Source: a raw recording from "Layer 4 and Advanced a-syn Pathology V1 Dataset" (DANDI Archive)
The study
Alpha-synuclein preformed fibrils, which seed Lewy-like aggregates, were injected into mouse primary visual cortex (V1). Neuronal calcium was imaged there in vivo, in layer 4 (Scnn1a-Cre:GCaMP8s mice, 3-6 months after injection) and at an advanced stage of pathology (Thy1-jRGECO1a mice, 11-13 months).

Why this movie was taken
It is one of many recordings collected to follow V1 activity; nobody chose it for what it shows. Live mouse 1845, 3 months after injection; the file does not say whether it received fibrils or was a control. The run is labelled DG, read as drifting gratings; stimulus times are not stored. Two-photon imaging of GCaMP8s, mainly in layer 4 excitatory neurons, which brightens when they fire and does not label aggregates. Left: fluorescence, fixed contrast. Right: same field, dF/F above each pixel's 30th percentile in this clip, 0% (black) to +58% (white); fine speckle is noise and embossed edges are tissue motion. Raw rate 10 Hz, 4 frames averaged, so 0.4 s per frame; 150 frames, 0 to 59.6 s, from raw frames 285-884 of 1500. Rigidly aligned (largest shift 2 px) and smoothed; bleaching uncorrected. Scale not recorded; view may be rotated or mirrored.

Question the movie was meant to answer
Which labelled cells, if any, change in fluorescence during the run, when, and are any changes shared between cells?

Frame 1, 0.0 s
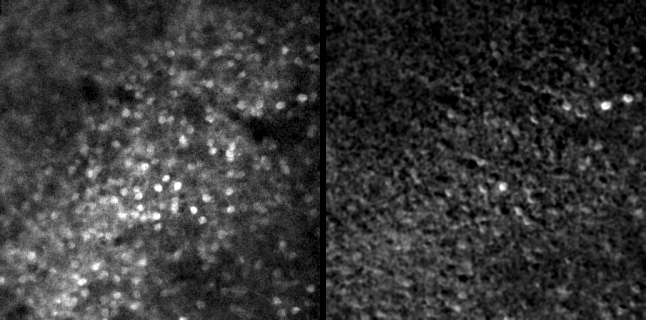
The tissue is primary visual cortex of a living mouse, with GCaMP8s mainly in layer 4 excitatory neurons, the cells that receive much of the thalamic visual input and pass it to the upper layers. When such a neuron fires, calcium enters through voltage-gated channels, binds the sensor and brightens the soma, and the signal falls as calcium is pumped out. Many small round cell bodies lie in a diffuse glow, probably from their dendrites, axons and out-of-focus cells, and the dark gaps among them are probably blood vessels blocking light. In other V1 work about 90% of layer 4 neurons responded to drifting gratings, each favouring certain orientations or directions (PMC7092962), so each grating should recruit a different subset. Fibril-seeded alpha-synuclein could disturb this balance, but this animal's treatment is unknown and aggregates are unlabelled.

At this moment activity is sparse. Three somata stand clearly above their own baselines: two neighbours beside a probable vessel and one within the dense central group. Most other bright cells show little dF/F, so their brightness reflects resting calcium, sensor level or focus rather than current firing. The neuropil in the densest region is faintly raised, perhaps weak shared input. One frame cannot say whether the three cells are rising or decaying, or whether a grating is on.

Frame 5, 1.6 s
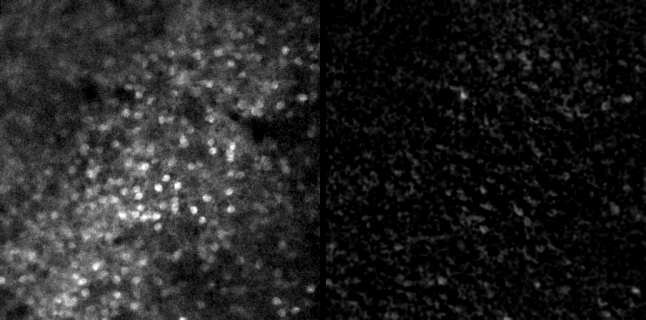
The three active neurons are returning toward baseline, so the opening view caught the falling part of their calcium transients, or at least no sustained firing. The soma in the dense group is still raised at 0.4 s and close to background from 0.8 s. The pair beside the probable vessel fades unevenly: one is near baseline by 0.8 s, while the other falls from about 55% to 15% above baseline by 1.6 s and never quite reaches it. Loss within about a second fits firing that stopped or slowed while calcium was pumped out and GCaMP8s released it; the slower cell may still be adding a few spikes.

The diffuse signal dips, rises at 0.8 s, then falls almost everywhere by a similar fraction, including where cell bodies are few. Those areas also glow with GCaMP8s, probably in dendrites and axons, so their dimming does not argue against neuropil activity. A broad neuropil change is plausible, although a brightness change could look similar. One small spot beside a dark gap is newly raised at 1.6 s, perhaps another cell starting to fire.

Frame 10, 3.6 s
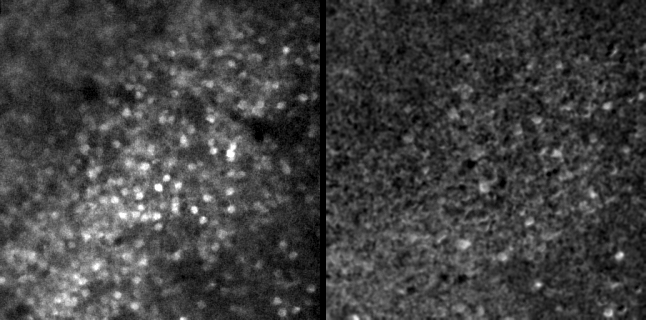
A few layer 4 neurons become active at different times while the field-wide signal falls and then recovers. The diffuse signal is lowest at 2.0 s and rises to 3.6 s, including where cell bodies are few. Neuropil calcium could produce this, since dendrites and axons fill those areas too; lateral tissue movement around 2.4-2.8 s adds embossing but cannot by itself brighten the whole field.

Against this background, the slower-fading neuron of the opening pair, near the probable vessel, stays raised from 2.0 to 3.6 s at about half its starting level, so it probably kept firing weakly. Another soma, below the dense group, brightens abruptly at 3.2 s and remains raised. A third, nearer the field's edge, peaks at 3.2 s and has weakened by 3.6 s, when a further isolated soma lights up. These compact, staggered rises fit separate bouts of spiking and calcium entry better than one synchronous event, though with no stimulus times they cannot be tied to a grating. The spot suspected at 1.6 s stays weak and never develops into a clear transient.

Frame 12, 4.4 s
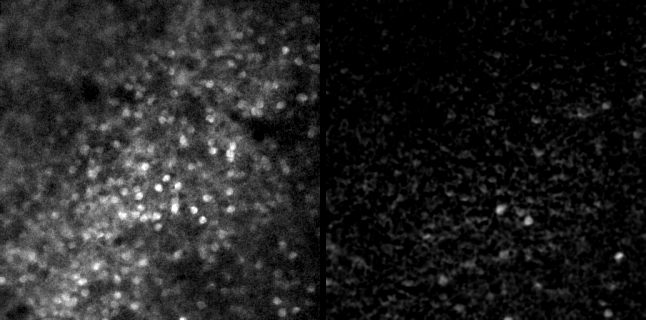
Two neighbouring layer 4 neurons at the edge of the dense group start a bout of firing. One rises from background at 4.0 s and the other builds on a faint signal at 3.6 s. Both still stand out at 4.4 s, although the field around them has darkened, so their somatic calcium probably is truly elevated. Their near-simultaneous onset could mean shared input or similar tuning, but one pairing may be chance.

The isolated soma that lit up at 3.6 s is brightest at 4.0 s, about 70% above its surroundings, and is declining at 4.4 s, so its main spiking probably lasted under a second. Two others, one below the dense group and one near the field's edge, also peak at 4.0 s and are faint by 4.4 s. The cell that rose at 3.2 s has now faded.

The diffuse signal drops by about a tenth at 4.4 s, even where cell bodies are few, while the labelled cells stay in place and equally sharp. GCaMP8s clears in a fraction of a second, so a fall in neuropil calcium after a shared burst of input fits well; a brightness change remains possible.

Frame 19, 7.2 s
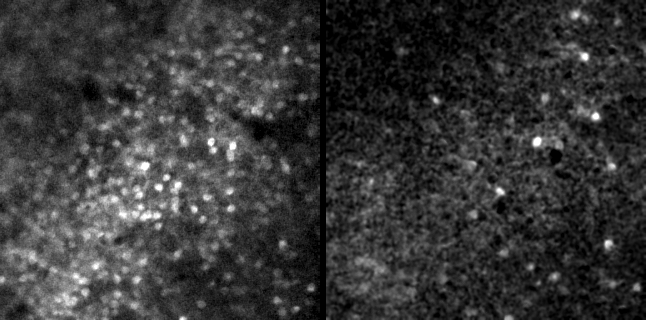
Several layer 4 neurons fire together at 7.2 s, mostly on the side with the probable vessel. The imaging plane is not visibly shifting: the surrounding somata keep their shape and position, and the strongest risers gain roughly 50-75% over their own surroundings in one or two frames. Shared visual drive or arousal is therefore plausible, though chance is not excluded. One strong riser lies near a brightly labelled soma that dips by about 20% from 6.8 to 7.6 s, and another near a dimmed soma in the dense group. Such opposite changes could be real, with a steadily active cell slowing as its neighbour fires, although slight tissue movement may add to them.

Earlier changes look more individual. The two neighbours end their bout one after the other: the first fades by 4.8 s, the second by 5.2 s, though the field is darkest then. Another soma stands out from 5.6 to 6.4 s and is gone by 6.8 s, while one nearby peaks around 6.4-6.8 s and weakens by 7.2 s, probably separate brief bouts of spiking. The diffuse signal recovers everywhere from 5.6 s, as expected if neuropil across the field shares an input.

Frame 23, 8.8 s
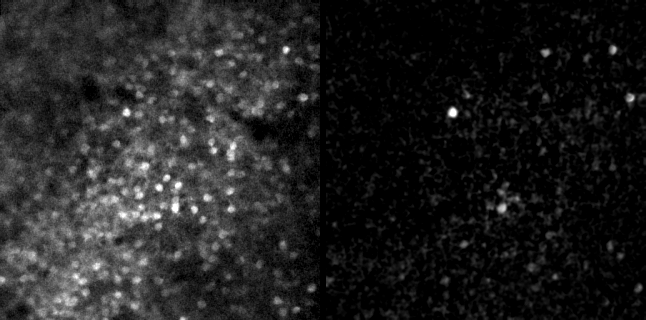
A well-isolated layer 4 neuron near the border of the labelled region starts a strong bout of firing. It is at background at 8.0 s, among the brightest cells in dF/F by 8.4 s, and still high at 8.8 s. A soma in the dense group also rises at 8.4 s and stays raised, and another in the upper part of the field peaks then but is weak by 8.8 s. The isolated sparse-side soma that peaked at 4.0 s peaks again at 8.4 s. Similar onsets in such separated cells could reflect shared visual drive or chance.

The co-active group of 7.2 s decays as separate neurons would. The strong riser near the bright soma by the vessel is brief, halved by 7.6 s, while its dimmed neighbour returns gradually. Three other somata on that side persist longer and fade separately, one after 7.6 s, one after 8.0 s and one after 8.4 s, fitting different spike trains or clearance after a common start.

The diffuse signal falls sharply everywhere at 8.8 s with no loss of sharpness, probably as neuropil calcium clears; the two persistent cells stand out despite it, so their own calcium is probably still elevated.

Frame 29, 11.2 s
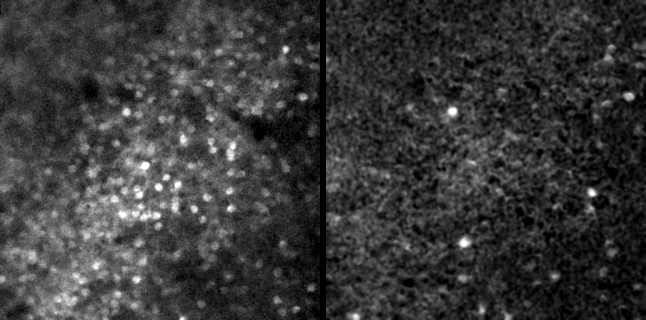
Layer 4 firing remains sparse, but some bouts now last seconds. The isolated border neuron stays above baseline throughout, dimming at 10.0-10.4 s and strengthening again by 10.8 s, even relative to its surroundings. Probably it kept firing or fired a second bout, since many earlier transients faded within about a second, although the field darkens and recovers with it and so exaggerates the dip.

A neuron on the sparsely labelled side emerges at 9.2 s, peaks near 9.6 s and persists to 11.2 s, even through the darkest frames. A close neighbour joins weakly by 10.8 s. Another, below the dense group, is modestly raised from 9.2 s and brightens sharply at 11.2 s, more than the surrounding tissue, suggesting added spikes. Meanwhile the dense-group soma active at 8.8 s is largely faded by 9.2 s.

These differing time courses argue against one common burst of somatic firing. The broad rise at 10.8-11.2 s covers the whole field in proportion to its resting glow, which fits a shared wave of neuropil activity; a change in overall brightness is not excluded.

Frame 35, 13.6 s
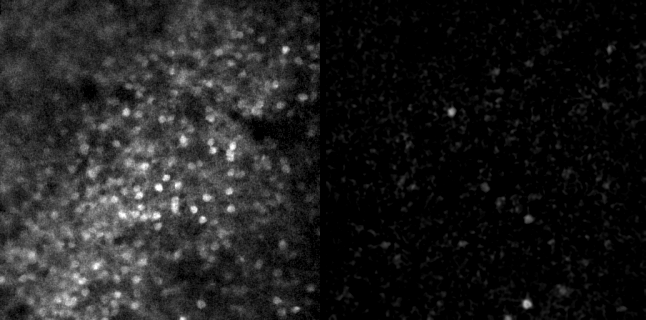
Layer 4 activity passes from one small set of neurons to another while the isolated border neuron stays active. That cell remains above baseline to 13.6 s, about 5 s after onset, which suggests repeated spiking because many briefer transients cleared within about a second.

The soma below the dense group is dimmer after 11.2 s but still raised through 12.4 s. A neighbour emerges at 11.6 s and is clear at 12.0-12.4 s; both are fading at 12.8 s and gone by 13.2 s. Their staggered onsets but similar endings could mean partly shared drive, or chance. The isolated sparse-side cell that peaked at 4.0 and 8.4 s brightens again, more weakly, at 12.0-12.4 s. The long-active cell on that side fades by about 12.4 s, and an upper soma peaks briefly at 12.0 s.

A new neuron on the sparse side, faint at 12.8 s, rises strongly at 13.2 s and stands out at 13.6 s despite the field-wide drop, so it probably fired. Embossing at 12.0 s and paired bright and dark spots in the dense group at 13.2 s suggest some movement rather than coordinated firing.

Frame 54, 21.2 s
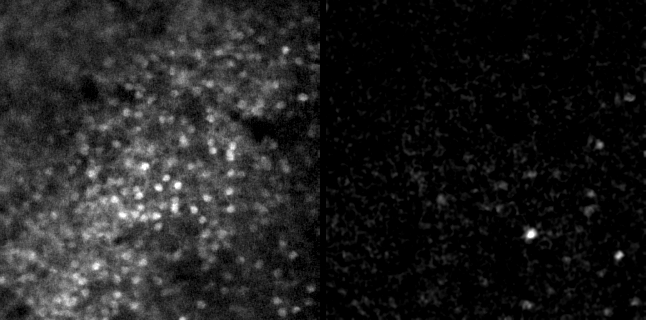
Layer 4 firing keeps passing between small sets of neurons, and the isolated border neuron ends its long bout. It is dimmer but still raised at 14.8 s and indistinct from its surroundings by 16.0 s, at least 6 s after onset.

Two close neighbours on the sparse side are active repeatedly: one stands out at 14.8 s, both do at 16.0 and 18.8 s, and they are faint by 20.0-21.2 s. This suggests sustained or repeated spiking, perhaps with shared input. Several somata near the probable vessel are raised at 17.6 s. By 18.8 s most have faded, while a dense-group soma and a second border cell stand out, then drop by 20.0 s.

At 20.4 s a neuron below the dense group and the isolated sparse-side cell brighten abruptly together, by about 65-85%, and both are still strong against the dark field at 21.2 s. The sparse-side cell has now peaked near 4.0, 8.4, 12.0 and 20.4 s, with only a weak rise near 16 s, so its firing seems paced at about 4 s, perhaps by repeated gratings. The broad 18.8 s rise is strongest where cell bodies are few, which could be neuropil activity; a brightness change is not excluded.

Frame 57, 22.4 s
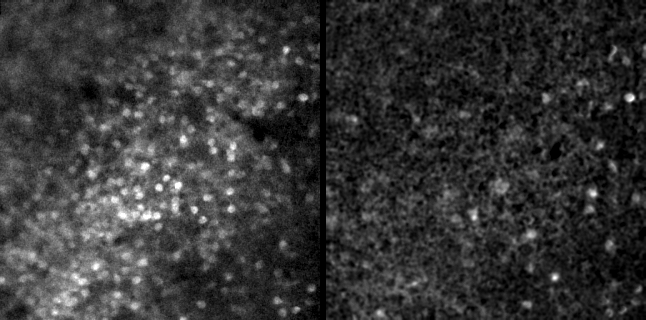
Layer 4 activity again moves to different neurons rather than rising as one burst. The soma below the dense group stays strongly raised at 21.6 s, then fades through 22.0-22.4 s, as expected if firing slowed and calcium was being cleared. Meanwhile a neuron at the field's edge, beyond the probable vessel, climbs from faint at 21.2 s to bright by 22.0 s and stays there, suggesting continued spiking. Two close neighbours on the sparse side, probably the earlier pair, brighten together at 21.6 s; by 22.4 s one remains clearer, so any shared drive did not keep them in step. A lower soma, faint at 22.0 s, stands out at 22.4 s.

The sparse-side cell that fired at 20.4 s falls from about half its surroundings' level again at 21.2 s to background by 22.0 s, completing a transient of roughly 2 s. Slight embossing at 21.6 s shows some movement but does not explain this graded decay. The diffuse signal recovers across the field, including where cell bodies are few, which fits returning neuropil activity, though overall brightness could contribute.

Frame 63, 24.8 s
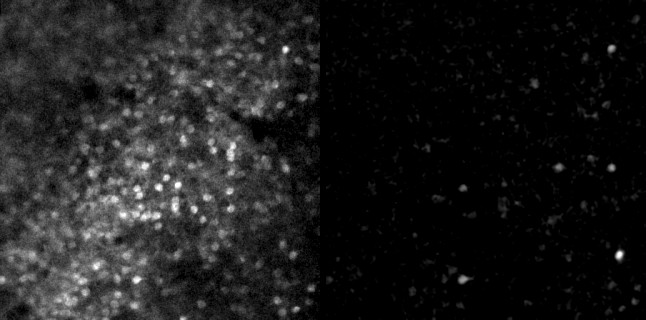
Layer 4 activity becomes more clustered here, with several neurons on the sparse side active in overlapping bouts. Many are the cells that fired together at 7.2-8.4 s, and the bright soma near the vessel dips again as they fire, so this looks like a partly repeated ensemble, as similar stimuli or inputs could produce.

The edge neuron from the last note is already weaker at 22.8 s, and the lower soma fades by 23.2 s. On the sparse side, one soma strengthens through 23.2 s, then dims at 23.6 s just as an adjacent neuron becomes bright. The adjacent cell is the roughly 4 s-paced neuron: it climbs to more than double its baseline at 24.4 s, 4.0 s after its last peak, and is still high at 24.8 s. A few somata near the sparse corner are raised together at 23.2-24.0 s and weaken by 24.4 s. Another sparse-side neuron is active from 23.2 s to the end, and by 24.4 s a soma in the lower labelled region joins.

Dark somata in a brighter surround at 24.0 s fit neuropil activity that silent cell bodies do not share, with some movement. The field-wide darkening at 24.8 s leaves the plane unchanged, so neuropil calcium probably fell.

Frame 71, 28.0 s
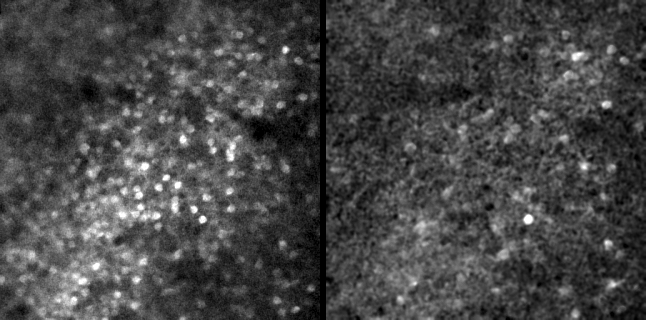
A layer 4 neuron below the dense group starts a strong bout of firing at 28.0 s. It is indistinct from background at 27.6 s and then among the brightest somata in both raw fluorescence and dF/F. Its gain far exceeds that of most cells, so abrupt calcium entry from a burst of spikes is likelier than a focus change. It does not fire alone: several somata near the probable vessel and on the sparse side rise within the same 0.4 s, after one of the quietest stretches of the clip around 26.0-26.8 s.

Before that, activity moves toward the upper field. The sparse-side neuron that was brightest at 24.4-24.8 s fades by 26.0 s, while an upper corner neuron, already weakly active, strengthens by 26.0-26.4 s and then declines, probably after renewed spiking. Another upper soma, faint at 26.0 s, peaks at 26.4 s along with several near the probable vessel, and most weaken by 26.8 s. A lower soma fires at 27.2 s and is much weaker by 28.0 s.

The diffuse signal also rises strongly to 28.0 s, about 4 s after its 24.0 s high. With so many somata joining, shared input to cells and neuropil is likelier than a focus change.

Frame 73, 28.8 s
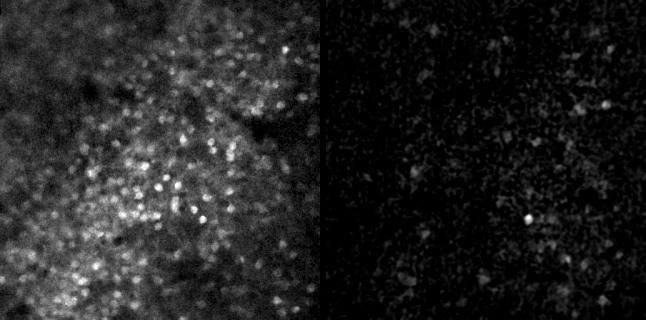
The layer 4 neuron below the dense group sustains the bout that began at 28.0 s. Its soma is about as bright at 28.4 s and, although dimmer, is still clearly the strongest dF/F signal at 28.8 s as the field darkens. Holding up for 0.8 s against that fall supports real calcium elevation, either from continued spiking or from calcium still clearing after a strong burst.

A smaller soma beyond the probable vessel also stays raised throughout, more weakly by 28.8 s. The upper-field soma that was bright at 28.0 s has largely faded by 28.4 s. In the lower sparse side, one soma weakens at 28.4 s as the 4 s-paced neuron beside it brightens sharply, 4.0 s after its 24.4 s peak, and is nearly back by 28.8 s. Arriving on schedule, this is probably a genuine brief bout rather than movement, and the neighbour firing just ahead may answer an earlier part of the same cycle.

The diffuse signal falls in two steps everywhere while the labelled cells stay sharp and in place, as expected if a shared neuropil response is ending; somatic firing drops with it.

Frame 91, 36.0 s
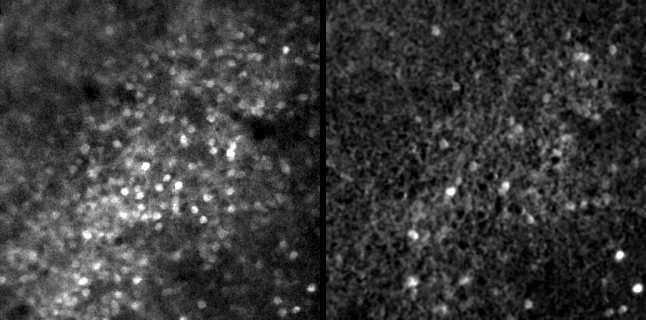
Layer 4 activity nearly disappears around 29.6-30.0 s, then returns in scattered neurons, some firing for seconds. The strong cell below the dense group is indistinct by 30.0 s, so its bout has probably ended. It is modestly raised again at 32.4 and 36.0 s, roughly 4 s apart, perhaps from weaker bouts.

An isolated cell among few other cell bodies jumps to over 50% above baseline at 30.4 s and stays modestly raised to 36.0 s, so it probably keeps spiking. One soma near the probable vessel stands out from 31.2 to 34.8 s and fades by 36.0 s. On the sparse side, an edge neuron is high from 33.6 s onward, which suggests repeated spiking. Its 4 s-paced neighbour peaks at 32.4 s and returns strongly at 36.0 s, so the two differ in timing. A dense-group neuron, faint at 33.6 s, peaks at 34.8 s and dims as another dense-group cell brightens.

The diffuse lull and the 36.0 s rise span the whole field and accompany fewer and then more active somata, so they probably include a real change in network activity. Streaks at 34.8 s show movement, which makes small changes there less certain.

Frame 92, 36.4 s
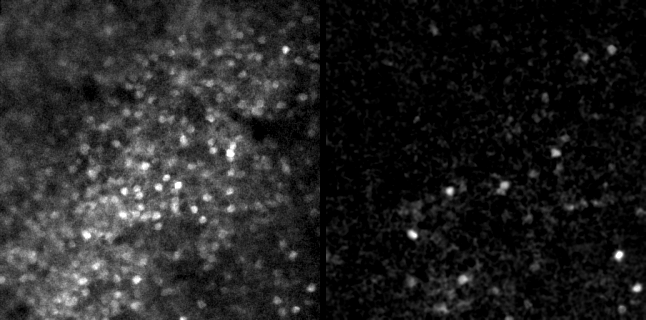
A small set of layer 4 neurons keeps its calcium raised while the diffuse signal collapses across the field. The fall takes only 0.4 s and includes areas with few cell bodies, but the labelled cells stay in focus, and GCaMP8s can clear this fast, so the end of a shared neuropil response is plausible; an overall brightness change is not excluded. Against it, the sparse-edge neuron remains among the strongest dF/F signals and two dense-group somata stay clear, one dimmer, which suggests that spiking continued or that calcium is still clearing.

Three cells go against the fall. The 4 s-paced sparse-side neuron brightens further to its peak, 4.0 s after its last, and a soma on the lower flank of the dense group and one in the upper corner also brighten, so all three probably fired more. Since they are far apart, shared drive or chance could explain the timing. A soma near the probable vessel also stands out now, but at 36.0 s it had bright and dark patches side by side, so movement may account for some of its gain. A lower soma and an isolated upper cell fade, and the general darkening exaggerates how much.

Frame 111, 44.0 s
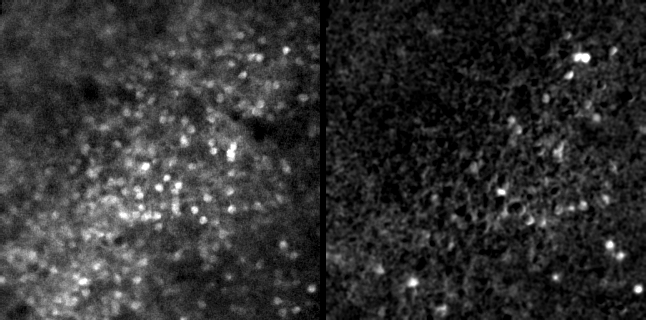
Layer 4 firing nearly drops out at 37.6 s, then rebuilds in a partly new set of neurons. The upper-corner cell stays faintly visible through the lull, strengthens by 38.8 s, remains raised to about 42.0 s and is weak by 42.8 s, so it probably spiked repeatedly. A sparse-side neuron is bright at 40.0 s and faint by 41.6 s, just as the 4 s-paced cell peaks again at 40.4 s. A dense-group neuron fires from 39.6 s and again, strongly, from 42.0 s; it remains clear for seconds, too long for a passing movement. A lower labelled soma peaks at 41.6 s and decays slowly through 44.0 s.

Two touching upper somata become the strongest signal from 42.4 s, peak at 42.8 s and stay raised at 44.0 s, when a nearby cell joins. Their large gain in both raw fluorescence and dF/F suggests real bursts, perhaps with shared input. The paced and edge sparse-side neurons return by 44.0 s, alongside an adjacent cell already bright at 42.8 s.

The lull and recovery appear in somata and neuropil alike, so they probably reflect network activity. Streaks at 38.8 s and dark rings at 44.0 s still indicate some movement.

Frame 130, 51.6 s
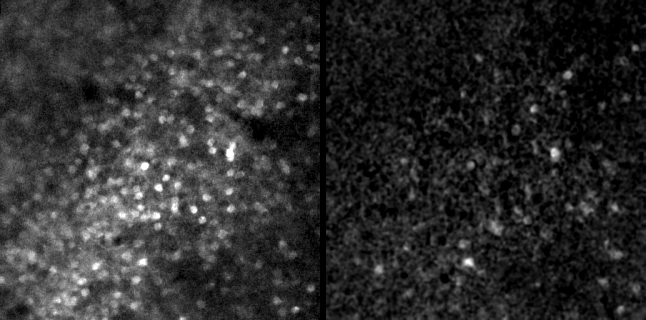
Layer 4 activity turns over again, but one upper neuron, the cell seen joining at 44.0 s, returns again and again to 51.6 s and is faintly visible even when the field is darkest. This suggests repeated spiking. By contrast, the touching upper pair and the sparse-side group are nearly lost by 45.2 s, though the field-wide darkening exaggerates their decline. The upper-corner cell brightens against that fall, stays high at 46.4 s and is weak by 48.0 s, so it probably truly fired.

A lower soma lights up at 48.0 s, remains visible in the very dark 49.2 s field and is gone by 50.4 s; a different lower cell is strong at 51.6 s. The 4 s-paced sparse-side neuron peaks at 44.4 and 48.4 s and is rising again by 51.6 s. A neuron beyond the probable vessel is raised at 46.4 s and again at 50.4 s, consistent with separate bouts. A soma near the vessel is raised at 48.0 s and again at 50.4-51.6 s.

The diffuse signal peaks at 48.0 s and collapses by 49.2 s without loss of focus, so neuropil activity probably falls with somatic firing. Crescents at 46.4 s probably reflect movement, not synchronous firing.

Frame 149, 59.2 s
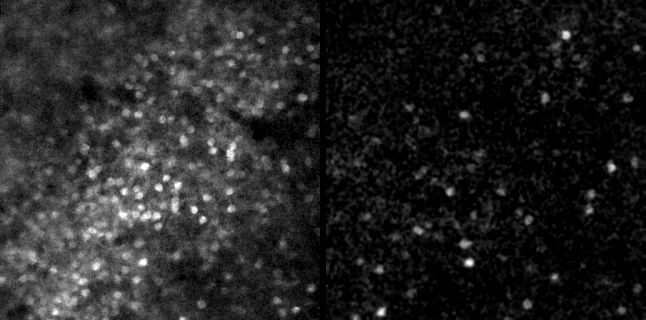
Layer 4 firing is scattered for most of this stretch, then many cells overlap at 58.4 s, when more somata are clearly raised together than at any earlier time, with the diffuse signal high too. This is still a minority, so shared drive is likelier than a whole-network burst.

The strong lower soma is weaker by 52.8 s, visible again in the very dark 54.0 s field, and bright at 58.0-59.2 s, which suggests renewed spiking. A dense-group neuron stands out at 52.8 s and again at 56.8 s, and an upper soma at 55.2 s and again at 59.2 s. The persistent upper neuron is still raised at 52.8 s and lost by 54.0 s, so its long run of bouts probably ended. The 4 s-paced cell peaks at 52.4 s but barely rises near 56 s, so its response is not guaranteed in every cycle.

A cell among few other cell bodies peaks at 54.8-55.2 s, is weaker at 56.8 s and is gone by 58.0 s. By 58.0 s, a soma above the dense group and one at the sparse edge are active; both peak at 58.4 s. The 55.2 s surge is strongest in cell-poor tissue; some movement accompanies it, so neuropil activity and motion may mix. Stimulus tuning and pathology remain unreadable.

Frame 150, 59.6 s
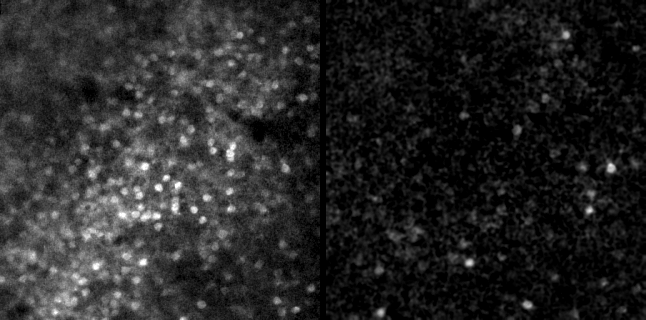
Layer 4 ends the clip with a few neurons holding raised calcium while others drop out as the broad 58.4 s activity wanes. The strong lower soma and the sparse-edge neuron stay bright at 59.6 s, which suggests continued spiking or calcium not yet cleared. Several others lose much of their signal within 0.4 s: a dense-group soma sinks to near background and a cell on that group's lower flank fades, while the soma above the dense group and the upper soma dim but remain visible. Their firing has probably slowed or stopped; the diffuse signal hardly changes between these frames, so the losses belong to the cells.

Against these losses, a soma between the dense group and the probable vessel newly appears, and one low on the sparse side brightens, so both probably fired. Of two close sparse-side neighbours, one strengthens slightly as the other dims, a difference too small to interpret firmly.

The clip therefore shows changing sets of neurons in partly overlapping bouts. No burst recruits the whole population, but cells overlap more than independent firing would, and many follow a shared cycle of about 4 s.

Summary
Layer 4 excitatory neurons receive much of V1's thalamic input. When they spike, calcium enters and GCaMP8s brightens the soma; clearance dims it again. Here small, changing sets of neurons were active over a diffuse glow, and much of this activity followed a cycle of about 4 s. Clearest was one sparse-side neuron that peaked at 4.0, 8.4, 12.0, 20.4, 24.4 s and then every 4.0 s to 52.4 s, with weak or missing responses near 16 and 56 s. An isolated border neuron rose at 8.4 s and stayed raised for at least 6 s, probably through repeated spiking. A cell below the dense group fired strongly at 28.0 s, and a touching upper pair became strongest at 42.4-42.8 s. Most somata were raised together at 58.4 s, still a minority. The diffuse signal swung with the same 4 s period, falling abruptly at, for example, 24.8, 28.8, 36.4 and 48.4 s, in proportion to resting glow and without loss of focus. This fits shared calcium in dendrites and axons better than focus or added stray light; neuropil in mouse V1 is known to respond to gratings coherently across the field (PMC5519560). Overall brightness changes and some movement may contribute.

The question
Largely answered. Individual neurons clearly changed: the border cell from 8.4 s, the cell below the dense group at 20.4 s and another at 28.0 s, and the upper pair from 42.4 s. Changes were partly shared. Somata overlapped more than independent firing would give, and about 32 of 267 measured cells followed the 4.0 s cycle even after the field-wide signal was removed, while none followed nearby periods. They fell into two groups peaking nearly half a cycle apart. A second run from this mouse shows the same 4.0 s rhythm in its diffuse signal, so the cycle is probably the grating schedule, though no stimulus times confirm it. No burst recruited the whole population. Which grating drove which cell, and any effect of alpha-synuclein, cannot be read here.

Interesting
1. Cells follow the 4 s cycle at two opposite phases. They may answer grating onset and offset, or two stimuli within a cycle. Fairly sure of the rhythm, unsure of its cause; align traces to the stimulus log and compare with blank trials.

2. Part of an ensemble recurs: several sparse-side neurons that fired together at 7.2-8.4 s did so again at 22.8-24.4 s, while a bright soma near the vessel dipped both times. The same grating may have returned, exciting some cells and suppressing another. Moderately sure; test over many repeats of each direction.

3. Bout length varies, from about a second to at least 6 s in the border neuron, and the paced cell's peaks range from barely visible to more than double its baseline. Tuning, adaptation, arousal or calcium clearance could differ, and pathology could alter any of these. Fairly sure of the durations, unsure of the cause; combine targeted electrical recording with imaging, in fibril and control mice.

